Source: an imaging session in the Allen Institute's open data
# A motor cortex neuron that answered the tone after one reward, and then only some of the time

For the first minute of this task, a mouse could have earned water by activating one particular neuron in its motor cortex, and that neuron did almost nothing. Then it fired a large burst and water arrived. On the very next trial it fired 0.6 seconds after the starting tone. Five rewards in, it was as quick as it would ever be.

It did not stay that quick. For minutes at a time the neuron often let the tone pass and fired seconds late, and then it recovered. The patch of cortex as a whole lit up at the start of slow trials as strongly as at the start of fast ones. What changed was which cells took part in a response that the tissue made nearly every time.

## The circuit and the task

Layer 2/3 of primary motor cortex is a recurrent network of excitatory neurons, held in check by local inhibition. It combines input from the thalamus and other cortical areas and drives the deeper layers that send commands out of the cortex. In ordinary motor learning nobody knows which of its cells are responsible for success. A brain-computer interface settles that by decree. The experimenter picks one "conditioned neuron" and makes reward depend on it alone.

Here 23 excitatory neurons, hand-picked from a patch 0.8 millimetres wide and 125 micrometres deep, were followed in a head-fixed male mouse aged four and a half months. They carried GCaMP6s, a protein that brightens when a cell fires and fades over about a second. After 3.6 minutes of recording at rest, the mouse performed 95 trials in 15 minutes. Each trial began with a water spout pulling back and, 0.18 seconds later, a tone. "The tone" below stands for both. The brighter the conditioned neuron, the faster the spout stepped towards the mouth. If it covered 6 millimetres within ten seconds, a lick released water. The next tone came about six seconds after the water, provided the neuron had gone quiet.

The mouse's earlier training is not documented, but it had collected two rewards from this spout minutes before. In the published version of the task, mice get a new conditioned neuron each day and improve over tens of trials (Daie and colleagues, 2026, bioRxiv preprint).

Activity is given in noise units, multiples of a cell's own frame-to-frame noise, after removing the background glow that all the cells share. An "event" is a rise of at least two such units within half a second, probably a burst of spikes. All measurements come from this one session.

## The response appeared within a few trials

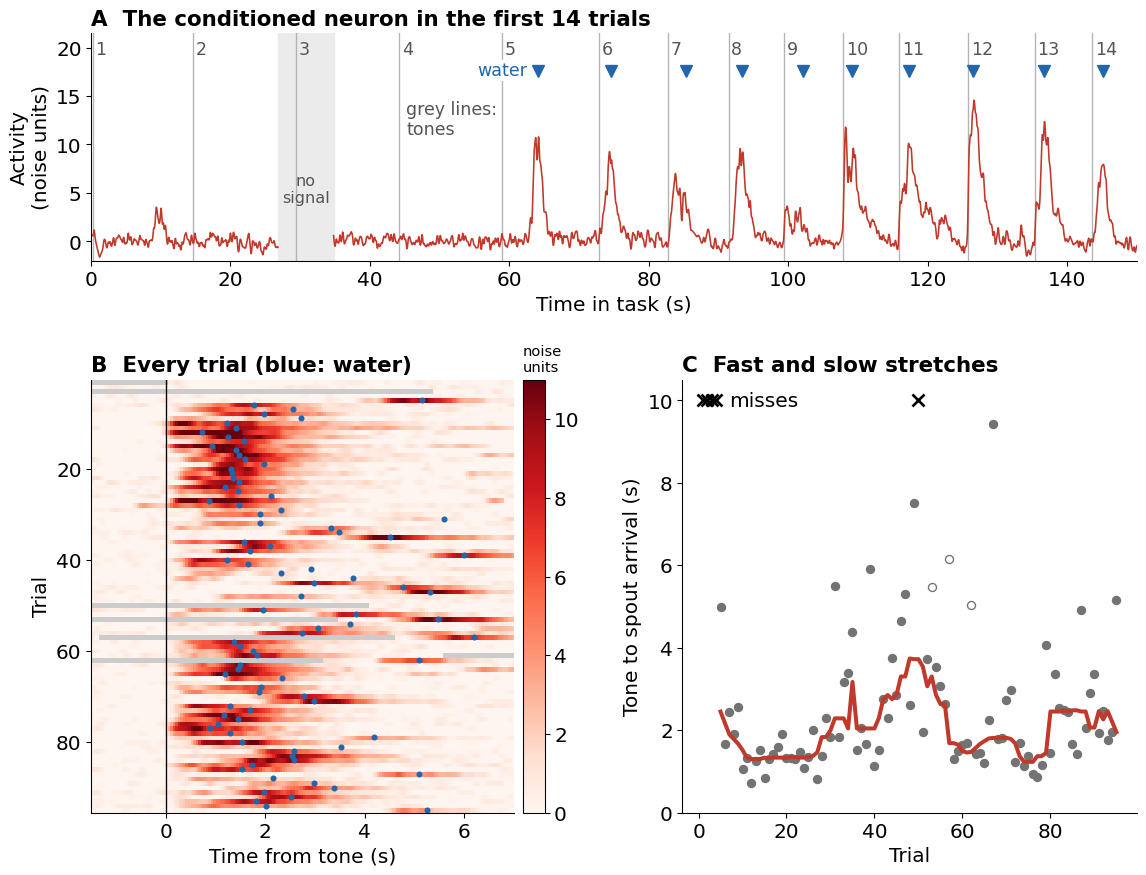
The conditioned neuron ignored the opening tones, and the first four trials failed, one of them with half its signal lost (A). On trial 5 it burst four seconds after the tone and earned the first reward. Its activity in the second after the tone averaged about zero up to that point, 2.3 noise units on trials 6 to 9, and 4.7 on trials 10 to 30. From trial 5 onward, 90 of 91 trials succeeded. The single miss was a trial in which the microscope lost its signal for the first four seconds.

That success rate is less impressive than it sounds. The neuron's resting activity, replayed through the same rule, would have delivered the spout within ten seconds in 52 to 63% of attempts. The real achievement was timing. Resting activity would have delivered it within two seconds in fewer than 10% of attempts, and task activity with the tones placed at random in 19%. The actual figure was 57% of the fully recorded successes. The neuron began firing within a second of the tone on 60 of 86 such trials after the first reward, with a median delay across all of them of 0.44 seconds.

Large bursts were not new: the first rewarded one reached 10.3 noise units, the largest at rest 10.9. But the task made them routine, raising the median peak from about 5 to 9. The experimenter lowered the activity threshold around the first reward, but the three fully recorded failures would probably have failed at the lower setting too, the first only narrowly.

A change this fast suggests that the circuit reused something it already had. The mouse probably produced an action or internal state that happens to drive this cell, was paid for it, and repeated it at the next tone. A plainer account also fits: the first drop of water roused an idle mouse, which resumed a habit that already involved the cell. With only four usable tones before that drop, the session cannot separate learning from re-engagement.

## Speed came and went over minutes

The early speed did not last (B and C above; grey bars and open circles mark lost signal, and the red line is a running median). The spout's median travel time was 1.3 seconds on trials 10 to 30. It rose to 3.0 seconds on trials 31 to 57, fell to 1.5 on trials 58 to 78, and ended at 2.5. Those boundaries were drawn by eye, but the clustering is real. Consecutive trials had correlated travel times (0.40, p < 0.001 against shuffled order).

A fading signal does not explain the swings, because they remained when the neuron's baseline brightness was held constant. Simple satiety cannot explain the recovery. The mouse also kept drinking much as before, with about 21 licks per reward in each of the first three stretches and 18 in the last.

Mice doing sensory tasks drift between minutes-long states of good and poor performance that track arousal and fidgeting (Hulsey and colleagues, 2024, Cell Reports). Something similar may be at work here. With ten seconds allowed, slowness also cost the mouse little, so there was weak pressure to hold on to the fastest solution.

## The surrounding tissue responded even when the neuron did not

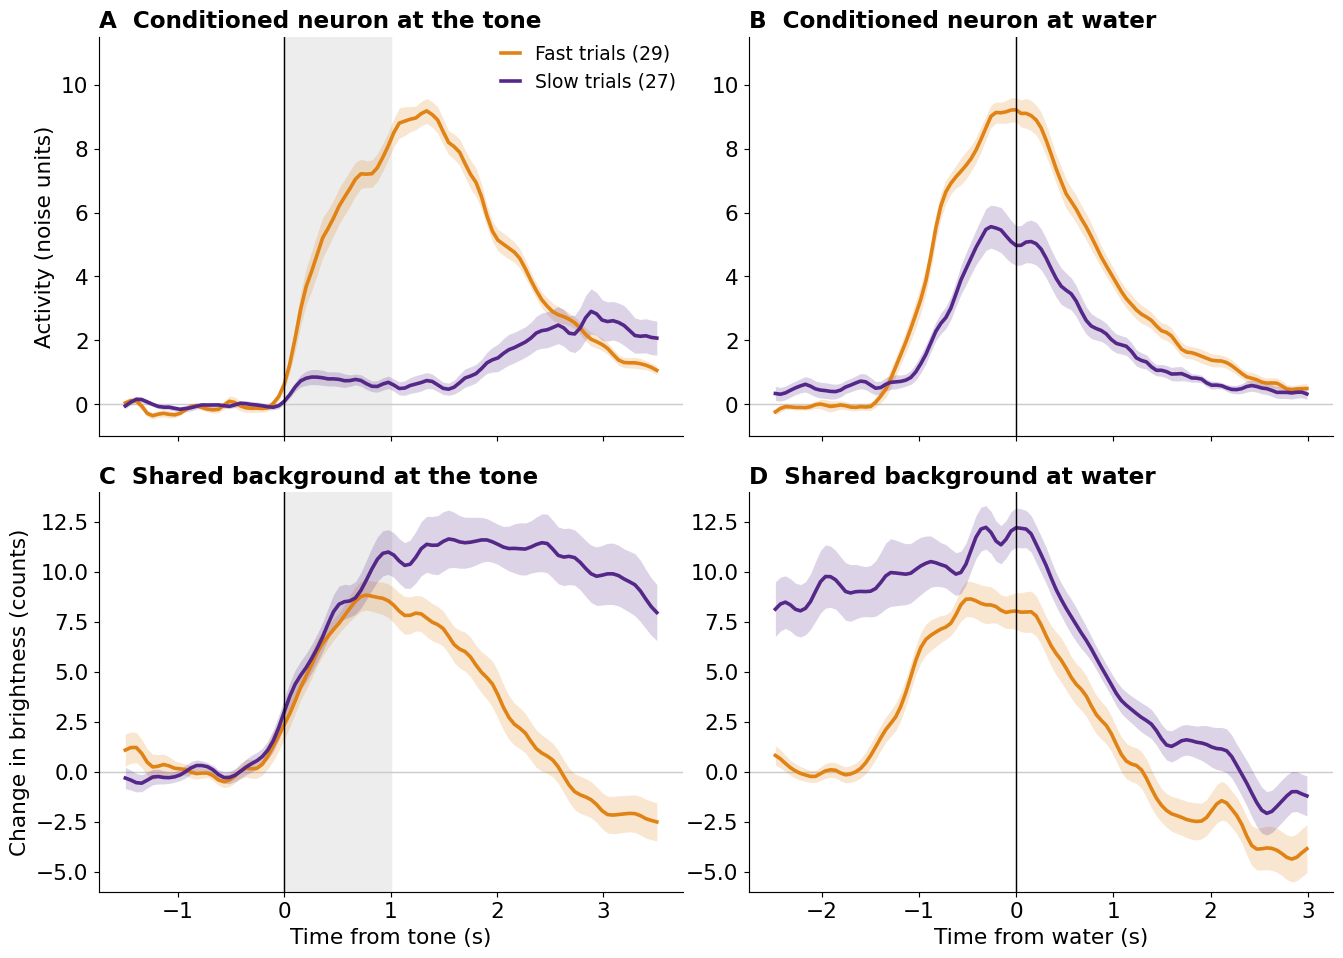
If slow trials were those in which the mouse missed the tone, the whole patch of cortex should have responded less. The shared background offers a test. This glow, common to the other cells, probably comes from the surrounding mesh of dendrites and axons. It rose in the second after the tone on 85 of 86 trials.

On fast trials, with arrival in under 1.5 seconds, the conditioned neuron rose by 5.6 noise units in that second. On slow trials, over 2.5 seconds, it rose by 0.8 (A; bands are standard errors). That difference is built in, since the neuron sets the speed. The background had no such constraint, and it rose by 6.8 brightness counts on fast trials and 7.7 on slow ones (C; p = 0.55). Across trials, the sizes of the two responses were unrelated (rank correlation −0.02).

The background then stayed up for as long as the job was unfinished. Two to three seconds after the tone it still stood 9.7 counts high on trials that had not yet ended, but only 0.6 on fast trials, where the mouse was already drinking. It fell when water came, whether that was early or late (D). Most slow trials, 21 of 27, were finished by a delayed burst starting about 0.9 seconds before water (B). These bursts began anywhere from the first to the seventh of the spout's nine steps, so no fixed spout position triggered them.

Other cells differed too. The conditioned neuron's closest partner also stayed quiet at the start of slow trials and fired late. Another cell did the reverse, rising by more than one noise unit after the tone on 11 of 27 slow trials but only 3 of 29 fast ones. Together, the first-second responses of the 22 other cells told fast from slow on 77% of held-out trials, against about 55% by chance. Some of this may be a reaction to the approaching spout.

The tissue therefore seems to receive a broad, dependable drive from trial start to reward, which could reflect the cue, arousal or the mouse's own movement. In the frontal motor cortex that controls licking, a go tone is known to arrive through the midbrain and thalamus and rapidly reorganise activity (Inagaki and colleagues, 2022, Cell). Such a pathway could start the broad response here, while more specific inputs decide which cells fire. One guess is that the mouse tries something on every trial, and only some of its attempts include the movement the conditioned neuron cares about.

## Ten other cells joined in, each bursting only occasionally

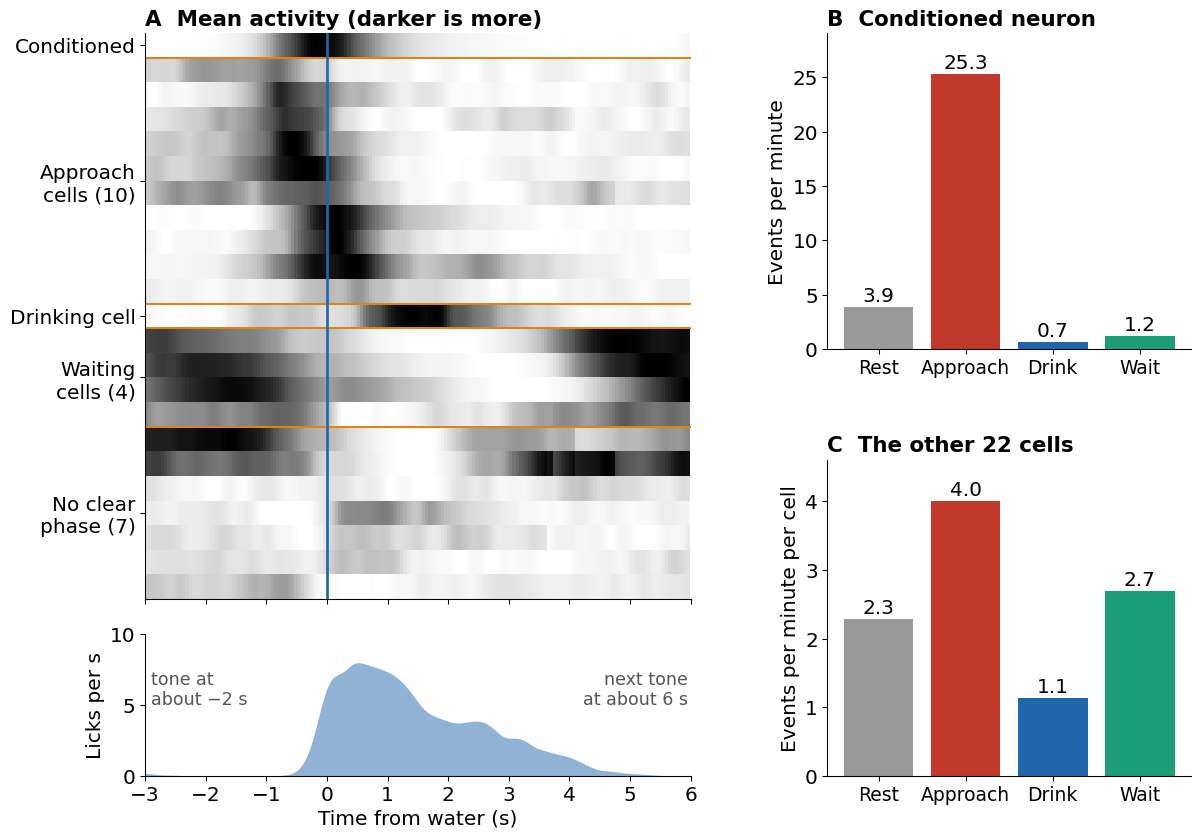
The cells divided the trial among themselves (A; rows are scaled to their own peaks, with weak cells left pale). Of the 22 other neurons, ten were reliably more active during the spout's approach, four during the wait between trials and one during drinking.

The ten approach cells were unreliable partners. Each had an event on only 6 to 32% of approaches, with a median of 21%, against 93% for the conditioned neuron. A rewarded trial nearly requires that neuron to fire, so its high figure is expected. Different small subsets of the group burst on different trials. Four of the ten also brightened slightly on about three quarters of their trials without an event, so weaker firing may be more regular than bursting.

The conditioned neuron's activity was sharply redistributed. It produced 3.9 events per minute at rest, 25.3 during approaches and 1.2 while waiting (B). Over the whole task its rate nearly doubled, to 7.1. The other cells barely changed on average, from 2.3 events per minute at rest to 2.6 (p = 0.5). This fits the published finding that the task changes activity sparsely. The effect was not exclusive, however: three other cells gained more mean activity between rest and task than the conditioned neuron did.

One possible mechanism is that broad drive brings many cells near threshold, while inhibition lets only a few burst at once. Reward would select for whichever inputs push the conditioned neuron over, regardless of which other cells follow.

## Drinking was the quietest part of the trial

One might expect motor cortex to be busy while the tongue works at about seven licks per second. This patch did the opposite. From 0.5 to 2.5 seconds after water, the 22 other cells produced 1.1 events per minute each, against 4.0 during approach (C above; p < 0.001 against time-shifted copies). That is half their resting rate, and the drop held with stricter and looser definitions of an event.

Twelve of the 23 cells fell significantly below their own task average, including both approach cells and waiting cells. The conditioned neuron had just two events in three minutes of accumulated drinking time. Its fluorescence decayed with a time constant of 0.9 seconds, about what the indicator does once firing stops. Only one cell preferred this period, and even it had only 13 events there across 90 rewards.

Rhythmic licking is generated in the brainstem and steered mainly by other parts of motor cortex, so these cells probably serve something the mouse stops doing when it drinks, such as moving a forelimb or bracing its body. Calcium imaging cannot tell whether they are actively inhibited or simply lose their excitation.

## Waiting cells fired before the tone but did not forecast speed

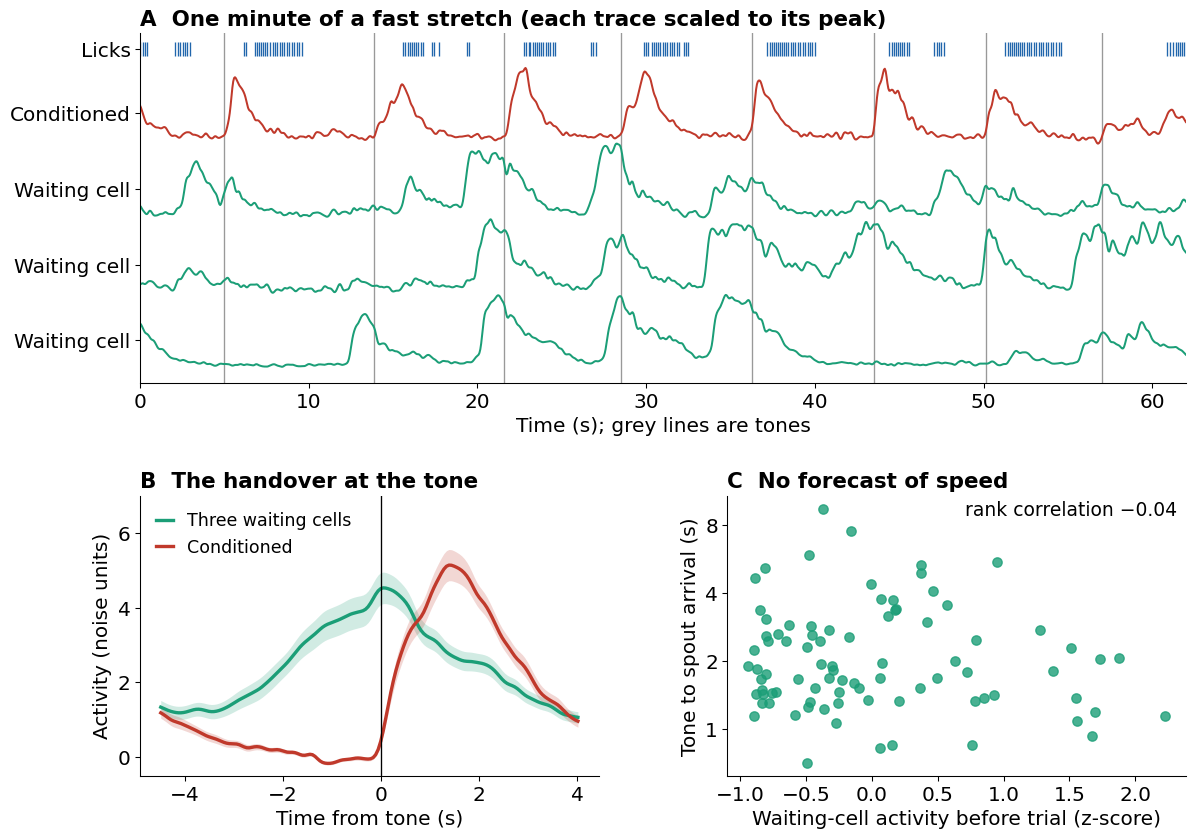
Three of the four waiting cells were strongly active. They switched on a median of 3.6 to 4.4 seconds after water, some 2 to 2.5 seconds before the next tone, and often stayed on for seconds. Their average looks like a smooth ramp (B), but single trials show abrupt onsets and many skipped turns (A). Each was active just before 36 to 55% of trials, and they tended to pick the same trials (pairwise rank correlations 0.26 to 0.51). Their onsets did not track the last lick, so they were not simply reporting the end of drinking.

After the tone their average activity fell as the conditioned neuron's rose. In two of them it fell even on trials lasting over two seconds, well before any water, so the trial's start may be their off switch.

This looks like preparatory activity, the state from which motor cortex launches an action. Daie and colleagues found that stronger activity before a trial predicted shorter trials, and that connections made by such neurons changed with learning. The three cells here did not show that predictive link. Their combined activity in the last second of waiting was unrelated to travel time (C; rank correlation −0.04, 95% interval −0.24 to 0.17). The median travel time was 1.8 seconds whether or not any of them was active. Nor did all 23 cells together give a reliable forecast. Two of the three had a faint link to the size of the conditioned neuron's response, about 0.2, too weak to trust.

They also arrived late. On trials 6 to 9, when the conditioned neuron was already answering the tone, the three were nearly silent beforehand, and one did not appear until trial 14. They may reflect a growing expectation of the next trial, or a posture adopted while waiting. Three cells cannot refute a result drawn from hundreds, but the conditioned neuron did not need these three in order to fire promptly.

## The task separated cells that had fired together at rest

At rest, two of those waiting cells were among the conditioned neuron's closest companions. Their activity correlated with its activity at 0.35 and 0.32, and the link was positive in both halves of the rest period. During the task the same correlations were −0.01 and −0.06. The cells now took turns, two before the tone and one after it.

Not every partnership dissolved. One approach cell, the partner that shared its slow starts, followed the conditioned neuron in both conditions, at 0.38 and 0.43. Across all pairs, correlations at rest were a weak guide to those in the task (rank correlation 0.24).

This need not mean that synapses changed. Cells that share a slow input at rest can be pulled apart when stronger, precisely timed inputs take over. The task also pushed in this direction, because activity in the conditioned neuron during the wait postponed the next trial. The finding is tentative: the neuron had only 14 events at rest, and the weaker pairing could be chance among 22 candidates.

## Seven cells had no clear place in the trial

Two of the remaining seven cells were vigorous but irregular, with more than five events per minute and a tendency to pause during drinking. One was the cell that favoured slow trials. The other five were nearly silent, at 0.2 to 1.2 events per minute. Three of those five had been about four times as active during the short rest period, so the task as a whole may have suppressed them.

All five quiet cells brightened during approach, but most of that glow belonged to the tissue around them.

## What the mouse was doing remains open

No pupil, eye or limb measurements were available, but the brain's own displacement hints at movement. In the last second before water, the tissue was shifted by half a micrometre or more in one direction in 39% of samples, against 1% while waiting. The tongue also touched the spout before it had fully arrived on 56 of 90 rewarded trials. The mouse was probably moving as the neuron fired, so this should not be read as control by thought alone.

The bursts were nevertheless not an artefact of that movement. They averaged 5.1 noise units when the tissue had not shifted and 6.5 when it had, and similar shifts between trials came with almost no signal. Background contributed only about 12% of their peak. Nor did the neuron simply follow general excitement: it fired as the largest background surge of the rest period began, but was silent at its peak.

One uncertainty affects the waiting cells. The apparatus commanded blue-light stimulation from about 2.3 to 3.7 seconds after each reward, in a mouse injected with an unnamed virus. The records do not say whether light reached the brain, but the background dipped by about three counts during the command. The quiet of drinking began well before it, and the waiting cells' onsets did not track its variable end. It could still have affected those cells or helped the mouse anticipate the tone.

The picture that best fits this session has two parts. A dependable cycle of waiting, approach and drinking runs through the whole patch of cortex. Within that cycle, the recruitment of any single neuron is loose. The rewarded cell joined in within a few trials, and its quickest response then faded, returned and faded again.

